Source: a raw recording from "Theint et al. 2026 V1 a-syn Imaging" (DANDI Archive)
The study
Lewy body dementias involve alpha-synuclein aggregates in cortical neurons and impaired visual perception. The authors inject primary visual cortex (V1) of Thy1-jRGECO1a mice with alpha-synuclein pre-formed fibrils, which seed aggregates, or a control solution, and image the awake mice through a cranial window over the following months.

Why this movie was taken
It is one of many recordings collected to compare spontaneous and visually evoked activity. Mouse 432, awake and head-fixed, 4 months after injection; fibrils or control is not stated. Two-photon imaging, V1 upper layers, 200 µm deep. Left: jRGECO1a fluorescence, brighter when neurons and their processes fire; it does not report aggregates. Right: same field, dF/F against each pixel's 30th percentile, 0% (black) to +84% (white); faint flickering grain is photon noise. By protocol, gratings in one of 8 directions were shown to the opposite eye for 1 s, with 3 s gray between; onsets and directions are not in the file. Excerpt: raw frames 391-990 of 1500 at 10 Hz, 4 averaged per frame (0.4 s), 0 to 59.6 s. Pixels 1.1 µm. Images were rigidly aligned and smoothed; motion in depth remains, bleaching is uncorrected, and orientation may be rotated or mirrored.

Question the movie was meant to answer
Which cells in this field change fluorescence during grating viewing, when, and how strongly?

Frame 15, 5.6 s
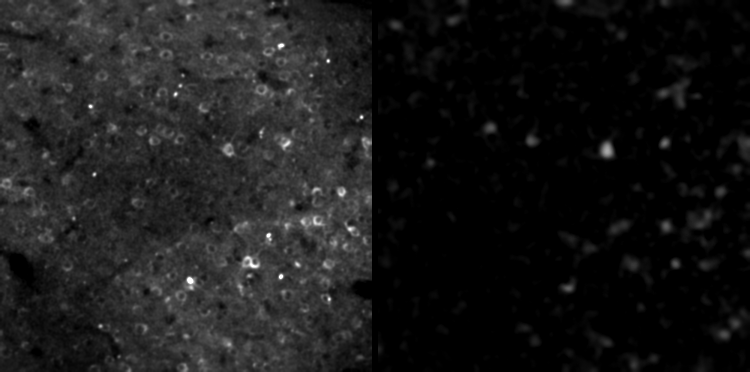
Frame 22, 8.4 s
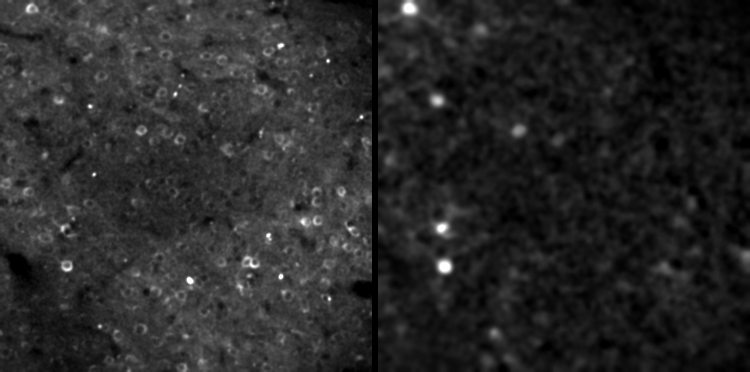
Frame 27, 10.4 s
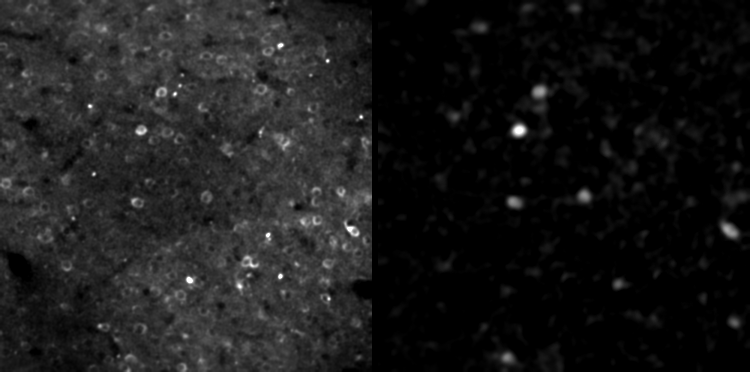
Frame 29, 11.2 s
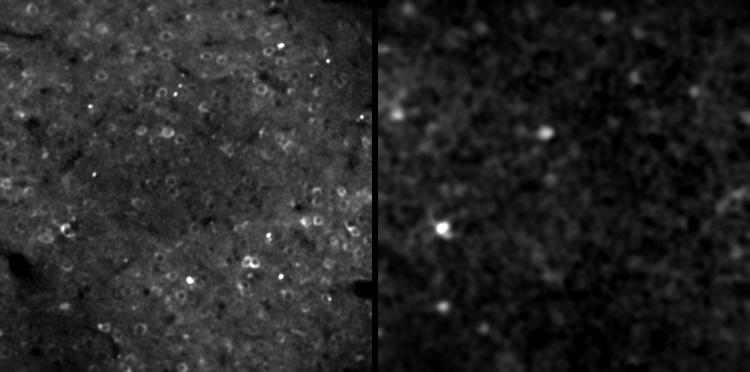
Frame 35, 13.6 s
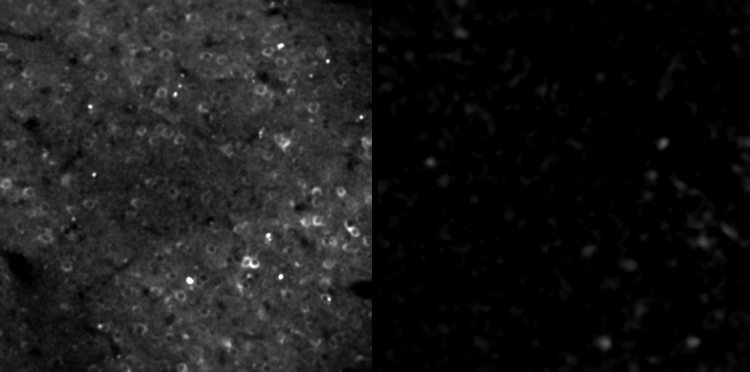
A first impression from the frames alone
Groups of cells return after exactly eight 4-s trials, revealing a hidden fixed order of grating directions. Seen: groups active at 1.2-1.6, 4.8-5.2, 9.2, 21.2-21.6 and 25.2 s return at 33.2, 36.8-37.2, 41.2, 53.2-53.6 and 57.2 s. The earlier tracking found this eight-cycle repeat in 23 of the 34 sites that fired in the locked window. Inference: eight directions at 4 s make 32 s, so stimulus timing and tuning can be partly recovered from the tissue although the file lacks onsets. Caveat: the clip holds less than two full sequences, so each cell gives at most one repeat.

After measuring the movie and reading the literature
Tuned cells reveal a repeating grating order
In this mouse's visual cortex the combination of active cells recurs 32 seconds later, as expected if eight grating directions were shown every 4 seconds in the same order each time and the cells simply responded to their preferred gratings.

The deciding test, a stimulus log or the full 1,500 raw frames, is not available, so the cause below is inferred.

Neurons in visual cortex prefer particular grating directions. If directions come in a fixed order, the same cells should become active once per cycle. The protocol in the record, eight directions with one every 4 s, predicts a 32-s cycle.

That is what the main movie shows. Population activity has a 4.0-s rhythm. With the field-wide mean removed, the pattern of active cells resembles itself most at 80 frames, 32.0 s (r=0.182). Pairing each trial with the one eight later beats all 5,039 other pairings, with or without high-pass filtering; lags 6, 7 and 9 give nothing. The +8 trial beats the +7 and +9 trials in 7 of 7 cases and is best of all in 5 of 7, with a small margin over the next-best pairing. Dropping the ten most contributing sites leaves rank 4, and random halves of the cells nearly always agree. Three quadrants are clear, the lower left borderline.

Several measurements go against the first reader's wording. Only 17 of 46, or 16 of 53, locked cells have their best later response at +8: about twice chance, but not two-thirds. Offsets 3, 5, 11 or 13 beat eight for four of the five named groups, and locked cells lie in the right half rather than mainly lower right. Short windows favour lag 8 at only half the phases.

Of five other movies, one from another mouse is equally clear (rank 1; 28 of 77 cells against 11 expected), one from the same mouse is weak and depends on a few cells, and three show nothing. A dataset-wide fixed order is therefore not established.

Could processing produce it? The same averaging, alignment and analysis give no peak in three movies, and focus does not recur at lag 8 in the main movie (-0.06), though it does partly in rec_16236315 (0.36). The excerpt holds under two cycles, which limits proof. Simulated block-shuffled orders never ranked first in 200 runs, but that simulation borrows this movie's templates. I put a fixed repeating order at about 88% here.

The source paper could not be opened, and its Methods may state the order. The nearest paper opened reports tuned responses to eight directions in this indicator approach (PMC6181368); predictable grating sequences in V1 are also known (PMC9981605; PMC10849505). What remains is useful for reusing these files, but biologically it is ordinary visual tuning.

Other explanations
1. Block-shuffled directions (each once per 8 trials, new order each block). Identity would be the best pairing rarely; in simulations built from this movie's own responses, identity ranked 1 in 0 of 200 block-shuffled runs and 197 of 200 fixed-order runs. The simulation borrows its response templates from the assumed fixed order, so it is a check of the statistic, not independent proof. About 4%.

2. Fully random order: predicts no lag-8 excess. About 1%.

3. Slow arousal or locomotion rhythm near 32 s. Should give a broad hump; the peak is about 2 frames wide, and the population mean was removed. The raw field mean is not special at lag 8 in the main movie (autocorrelation 0.19; 0.45 at lag 5, 0.50 at lag 10). In rec_16236315 the field mean is highest at lag 8 (0.51), which a repeated stimulus or a rhythm could both give. About 4%.

4. Processing or focus artefact. Same pipeline gives nothing in three movies; result holds without high-pass; focus measure at lag 8 is -0.06 in the main movie. Against a clean bill: it is 0.36 in rec_16236315, although larger at lags 5 and 10. About 2%.

5. Learned replay or prediction: not required, not testable without omitted stimuli. About 1%.

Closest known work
Nearest: PMC6181368 (opened at search terms): Thy1-jRGECO1a V1 layer 2/3 cells give tuned responses to gratings in 8 directions. Same indicator approach and stimulus kind; anesthetized, directions known. What is left as new: only that the order repeats in these particular files, read from the cells without labels.

PMC9981605 (opened at search terms): mouse V1 two-photon responses to random versus predictably rotating gratings. Ordered gratings too; labels known, question is expectation.

PMC10849505 (opened at search terms): V1 responses to repeated fixed four-grating sequences, with stimulus identity and timing decoded. V1 activity carries sequence position there too; differs in training and labels.

PMC8643497 (opened at search terms): alpha-synuclein seeding and cortical imaging; the passages returned say nothing on gratings.

PMC6418869 (opened at search terms): drifting stimuli in 16 directions in adult mouse V1; no order inference in the passages returned.

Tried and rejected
Cross-movie matching of folded 80-frame similarity matrices gave p=0.005-0.015 for every pair, including movies with no lag-8 effect. Rejected: block permutation breaks the near-diagonal autocorrelation band, so the null is unfair.

Predicting stimulus phase from raw frame numbers (one common trigger) failed: mean response phase modulo 40 raw frames differs between movies, and predicted shifts were mostly not the best.

My first frame-lag profile subtracted phase means, creating false dips at multiples of 10 frames; discarded and redone.

Recovering directions from the 8x8 similarity matrix: not unique, and not in agreement between the main movie and rec_16236315.

Not runnable: lag test on all 1,500 raw frames, and comparison with the stimulus log.

